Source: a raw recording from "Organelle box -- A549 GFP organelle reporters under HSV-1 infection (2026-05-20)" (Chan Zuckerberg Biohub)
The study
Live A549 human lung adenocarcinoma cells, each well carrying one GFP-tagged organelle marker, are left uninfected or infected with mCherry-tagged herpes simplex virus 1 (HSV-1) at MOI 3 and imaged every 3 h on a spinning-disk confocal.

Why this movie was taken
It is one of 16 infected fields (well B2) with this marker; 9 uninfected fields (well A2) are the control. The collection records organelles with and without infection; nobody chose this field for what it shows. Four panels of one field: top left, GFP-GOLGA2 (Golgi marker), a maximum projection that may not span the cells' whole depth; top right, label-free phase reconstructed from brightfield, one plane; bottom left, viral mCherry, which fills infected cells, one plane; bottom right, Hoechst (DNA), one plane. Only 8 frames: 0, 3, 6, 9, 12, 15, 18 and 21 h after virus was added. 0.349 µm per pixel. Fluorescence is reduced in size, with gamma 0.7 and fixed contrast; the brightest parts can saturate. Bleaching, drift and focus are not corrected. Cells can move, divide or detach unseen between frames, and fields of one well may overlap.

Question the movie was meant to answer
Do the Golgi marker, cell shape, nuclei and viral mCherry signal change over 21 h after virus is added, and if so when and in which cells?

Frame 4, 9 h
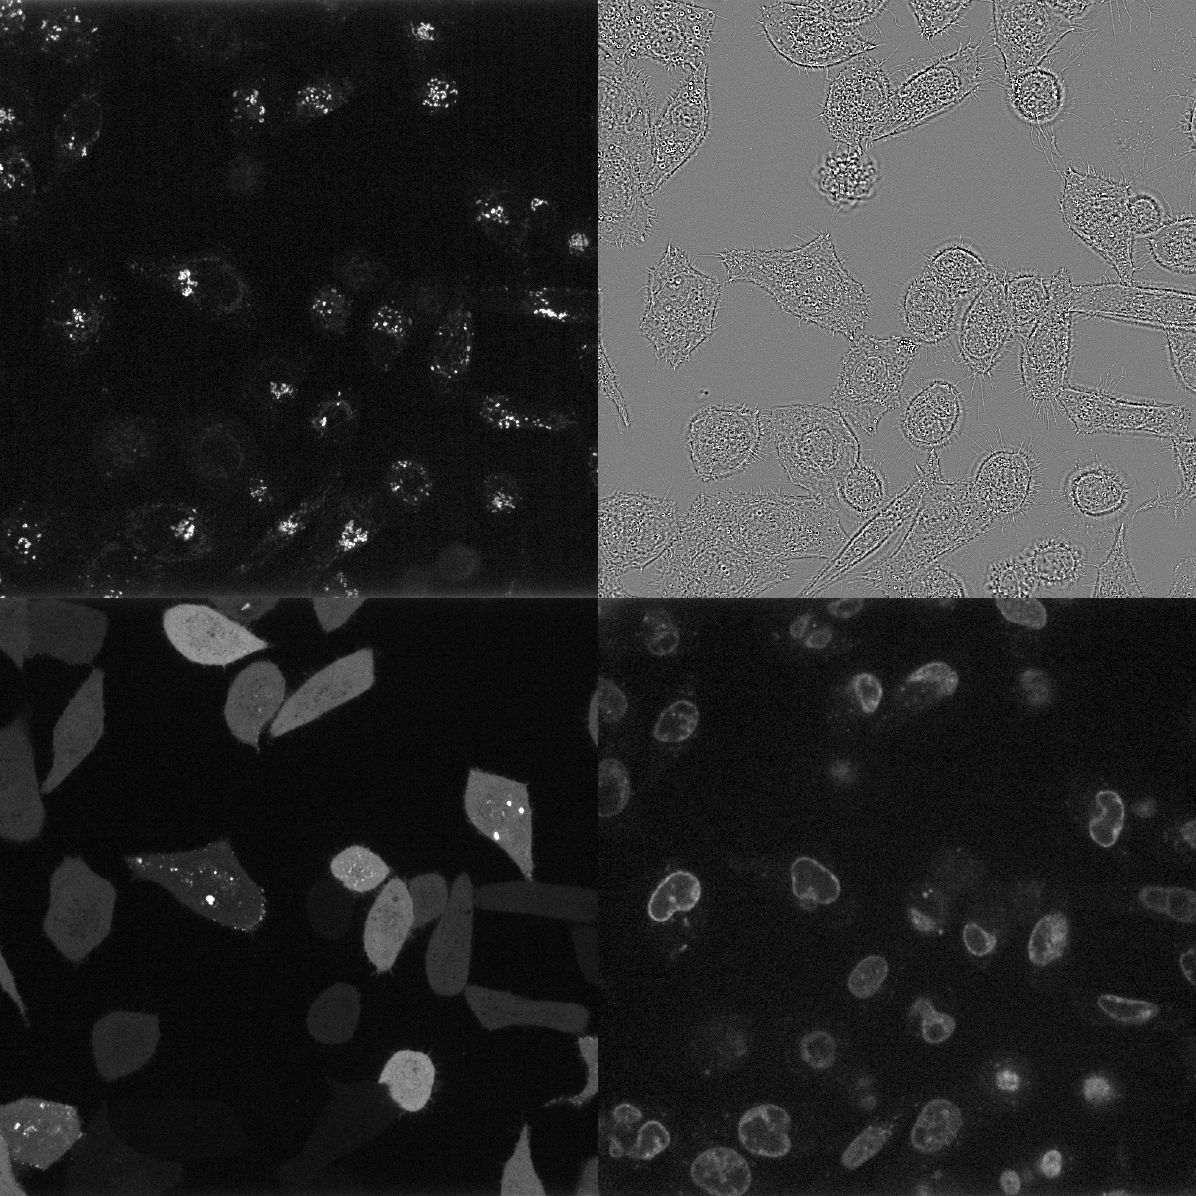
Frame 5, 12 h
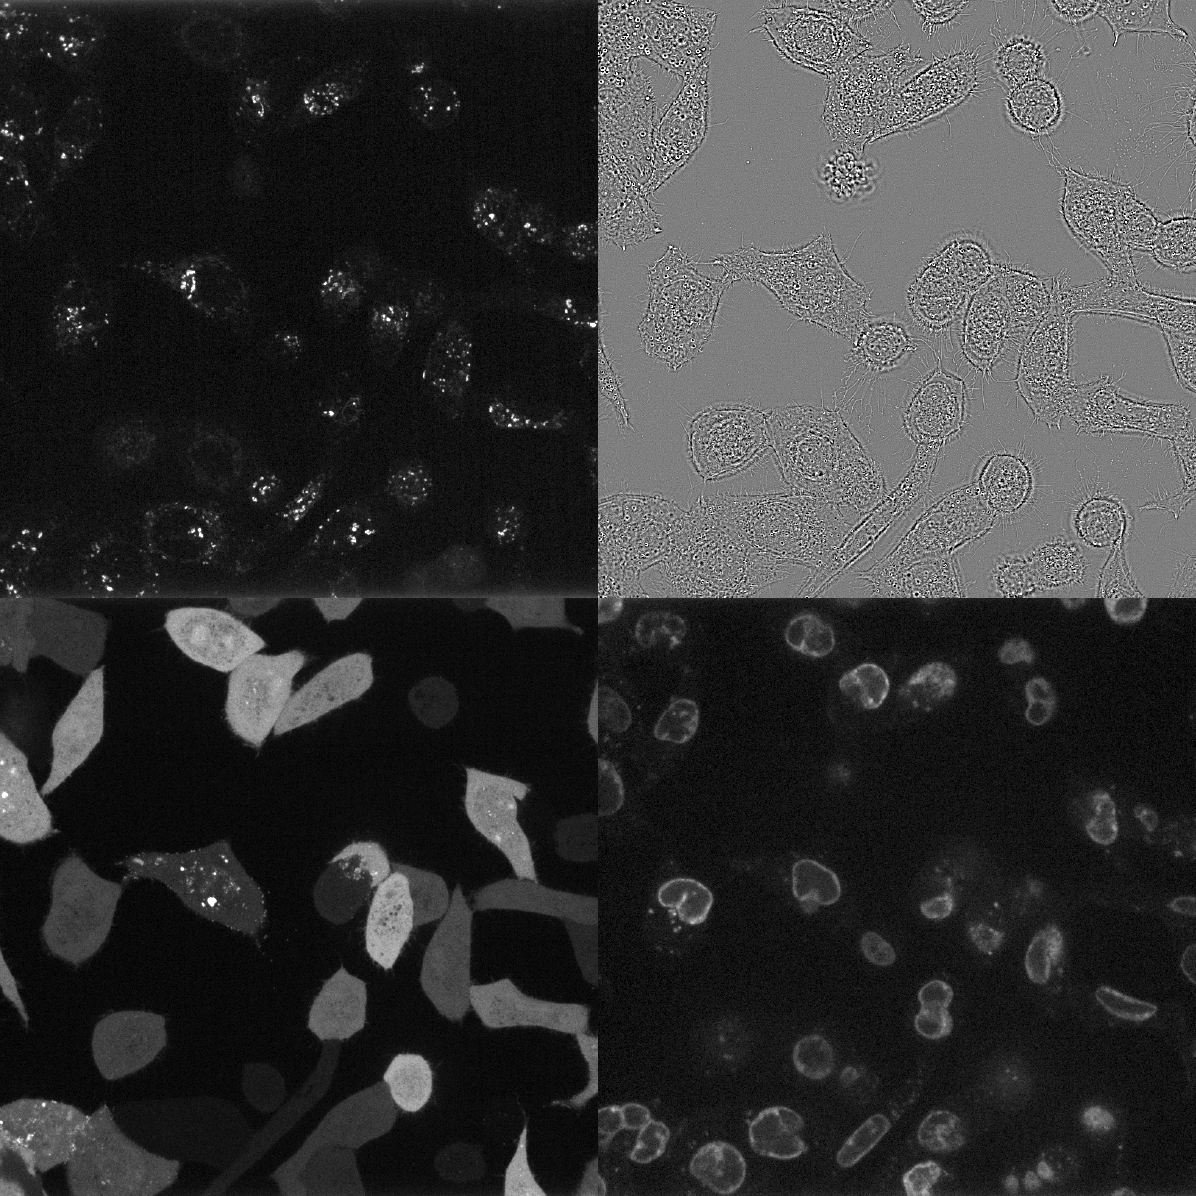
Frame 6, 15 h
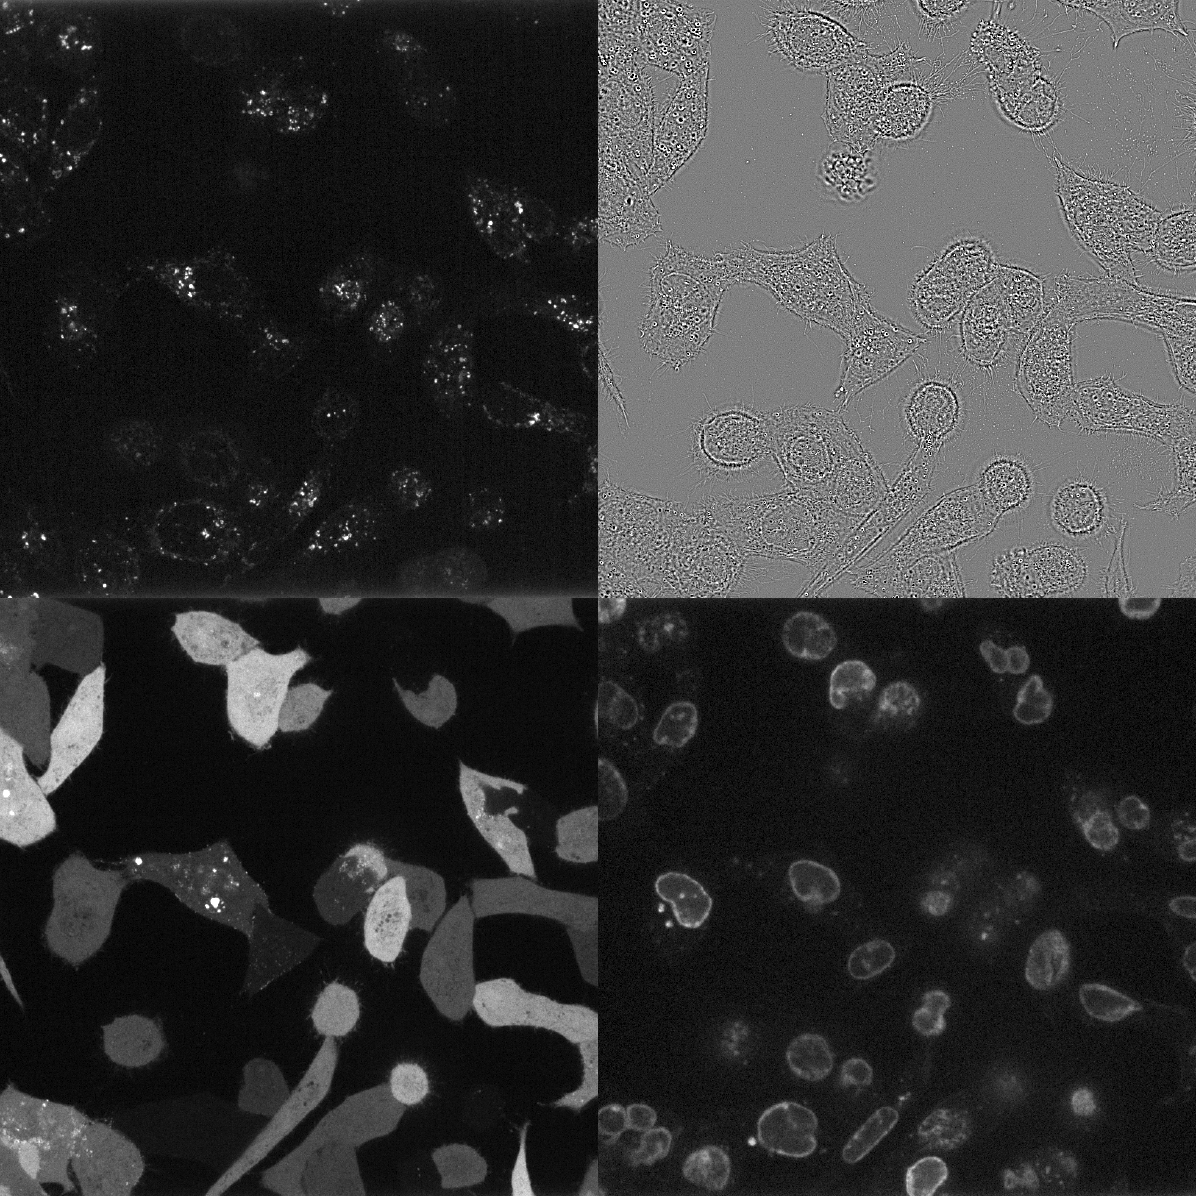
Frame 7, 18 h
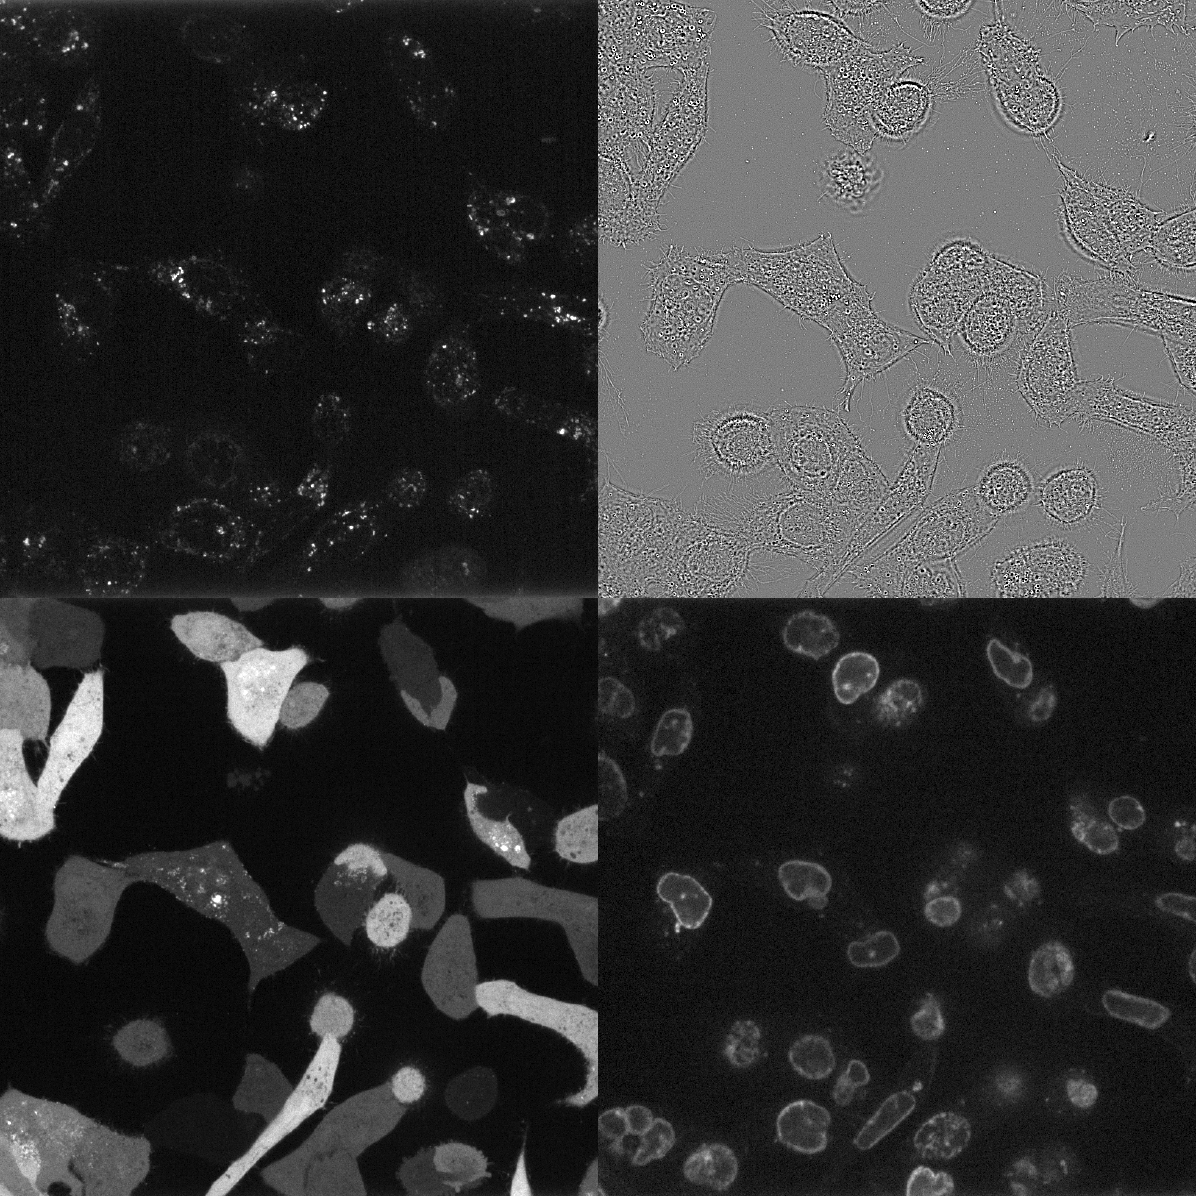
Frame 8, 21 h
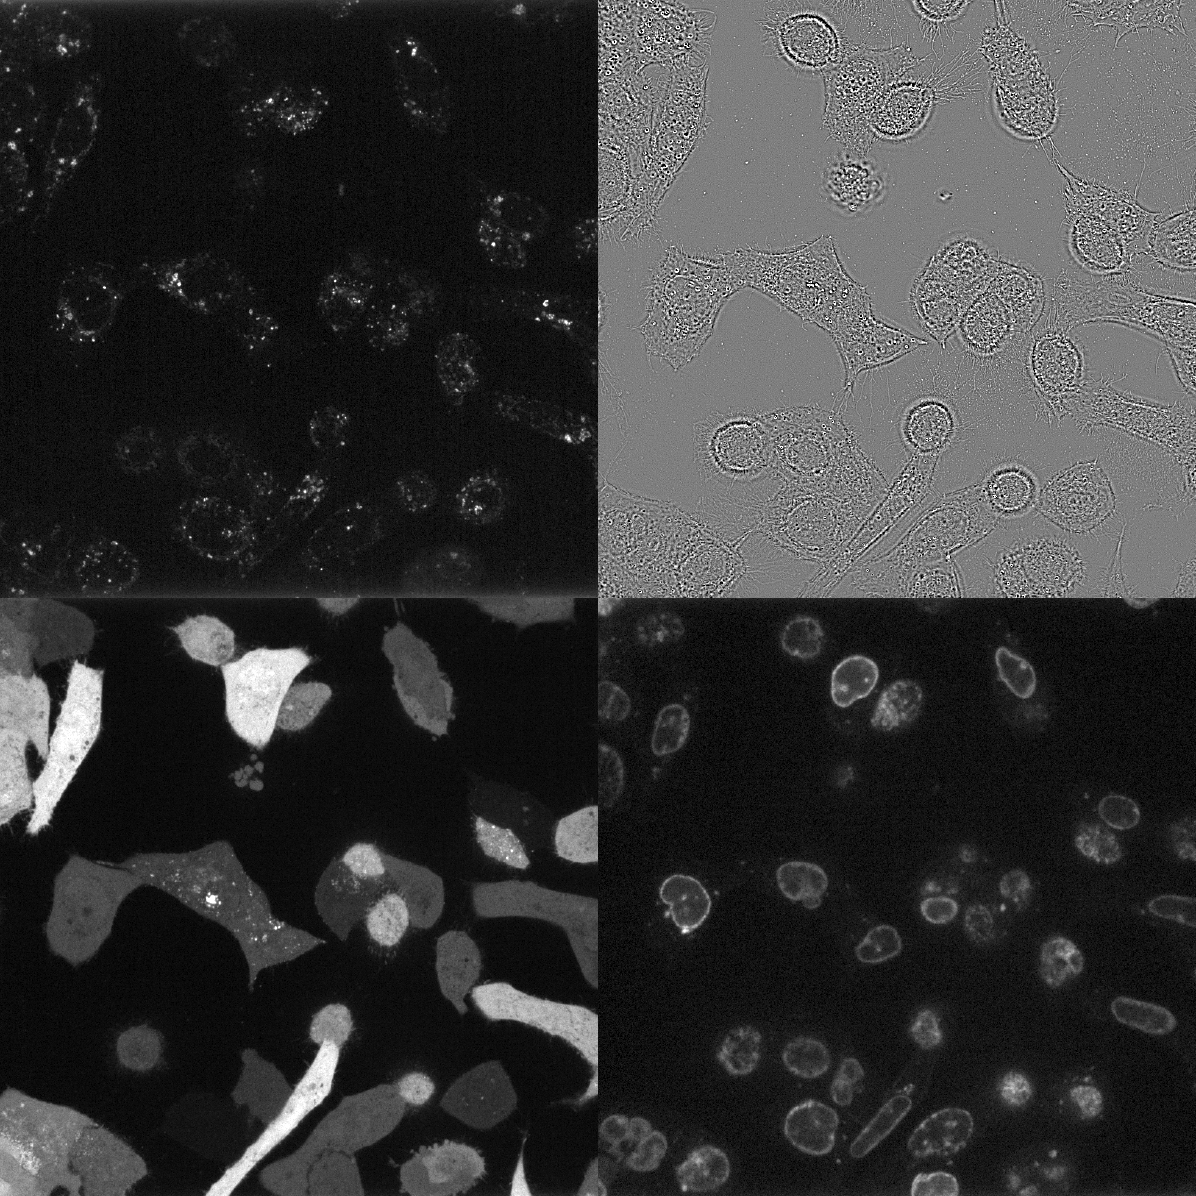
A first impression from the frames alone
MCherry step between two touching cells disappears within one interval: possible two-nucleus fusion. At 15 h the triangular cell is far dimmer than the pointed cell across a sharp edge. At 18 and 21 h the pair looks continuous, with puncta at the junction and in the former triangular cell and with separate nuclei. HSV-1 glycoproteins can fuse cells, and mCherry would equalise quickly after a pore opens. The pointed cell hardly dims when the other rises, so simple dilution is not evident. Puncta in the triangular part at 18–21 h, absent at 15 h, are additional suggestive evidence of transfer. Independent expression with an unresolved border remains possible.

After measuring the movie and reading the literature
Brightness step lost between two cells: fusion unproven
In one pair of touching herpes-infected cells, a sharp brightness difference seen at 15 hours was gone at 18 and 21 hours, which could mean that the cells fused or that the dim cell simply caught up on its own, and these images cannot settle which.

The tests that would decide this, bleaching or a membrane marker, cannot be run on these images. What follows concerns one pair of cells.

Herpes simplex virus can fuse cells, so a vanishing brightness step between touching infected cells is a fair hint of fusion. The step is real. The smaller cell is separate and mCherry-negative at 9 and 12 h. At 15 h it is faintly positive and meets its neighbour at a sharp edge, 34 units against 87. At 18 and 21 h the largest step in the neck (log 0.15 and 0.20) is no bigger than inside a single cell (0.25 and 0.23), while the same scan detects visible borders in two other pairs (0.37-0.52). Steps below about 25% would be missed. Two nuclei and two Golgi clusters remain. The first reader's puncta argument fails: faint puncta were already present at 15 h. The bright clumps appearing later at the contact cannot be assigned to either cell.

Is it fusion? Against it, the small cell was already positive before the step vanished, and its rise of +62 units in 3 h is ordinary: 9 of 9 intervals in six comparison pairs rose at least as much, and 2 of 4 isolated cells did. Elsewhere dim cells converge gradually with the border still detectable part-way, as in B_2_14 pairs B and E. The donor's median never falls.

For fusion, the target is the most abrupt case measured: its ratio jumps from 0.29 to 0.91, while 0 of 9 comparison intervals reached 0.9 from 0.55 or below. A dim donor makes a match easier, but that is inference. Few cells land near the donor's level (0 of 4 isolated, 1 of 9 comparison), and this one is still close at 21 h (1.07 by box, 1.14 by region). Phase lines at the contact fade (by eye), and one box near the junction shows the donor pausing (98, 98). Total mCherry rises smoothly, fitting either reading. The comparison pairs are themselves not proven unfused.

mCherry is a single plane, not a projection, but one plane and 3 h gaps could hide an oblique border. I put independent catch-up at 50%, fusion at 45%, overlap at 5%.

The record says nothing on fusion. Staggered mCherry onset is published (PMC5671993), as is fusion between HSV-1-infected cells (PMC5962101), usually with drug or mutation (PMC13556964). Either reading is of a known kind.

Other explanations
(a) Fusion of two infected cells between 15 and 18 h, about 45%. FOR: abrupt loss, flat profile across the neck at 18 h (91-103 either side apart from puncta), no detectable residual border at two time points, phase lines at the contact at 15 h not evident later (by eye), donor pause near the junction (98, 98). The budget allows it: pair mass 674k, 895k, 1190k, 1469k from 12 to 21 h, so synthesis could mask dilution. AGAINST: no fall in the donor; mixing alone at 15 h would give about 79 per pixel against 105 observed at 18 h (arithmetic), so about a third more mCherry must be made in the interval; Golgi clusters stay apart; recipient already expressing.
(b) Overlap, with the single optical plane missing the edge, about 5%. FOR: wedge-shaped contact at 15 h, nested cells common. AGAINST: both lobes still need matching levels.
(c) Display, projection or excerpting artefact: mCherry is one plane, not a projection or average; gamma was undone; saturation and bleaching do not explain it. One plane and 3 h gaps could hide an oblique border or the order of events.
(d) Slow exchange through small openings: not excluded, not separately testable, counted within (a).

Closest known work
Nearest opened for the favoured reading: PMC5671993 (passages): time-lapse of mCherry HSV-1 in Vero cells, onset differing by more than 3 h between cells at MOI 5. Same: staggered onset. Differs: nuclear mCherry, first 10-12 h, no neighbour pairs.
PMC6570482 (opened, passages): live ICP4-YFP HSV-1 in fibroblasts; later onset peaks at 8 and 11 h, probably secondary infection. Differs: reporter, cell type.
Nearest opened for fusion: PMC5962101 (passages): wild-type HSV-1 plus salubrinal forms syncytia in Vero cells, infected cells preferring infected partners. Differs: drug, fixed cells, three or more nuclei.
PMC10675736 (opened, passages): one isolate strongly syncytial, another with a small portion of membrane fusion, fixed Vero cells.
PMC13556964 (opened, passages): review; clinical isolates rarely syncytial, syncytial mutants easily isolated.
Not opened: PMC10892784, PMC10901367, abstracts only.
Left as new: at most one live, unproven two-cell example in A549.

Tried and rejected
Straight-line profile: left the cell at the concave edge, replaced.
First two step scans: dominated by the donor nucleus and by puncta; the third, with puncta masked, a single-cell null and positive controls, replaced them and went against my first, more confident draft.
Isolated-cell tracking: only 17 tracked intervals, 4 usable (rises 27, 28, 124, 198), too few for a firm null.
Mass budget: does not separate the readings.
Puncta count: not a clean test of transfer.
B_2_14 pair A: boxes fell partly in gaps, so not used.
Comparison pairs were picked by eye with manual boxes; they are not a census.

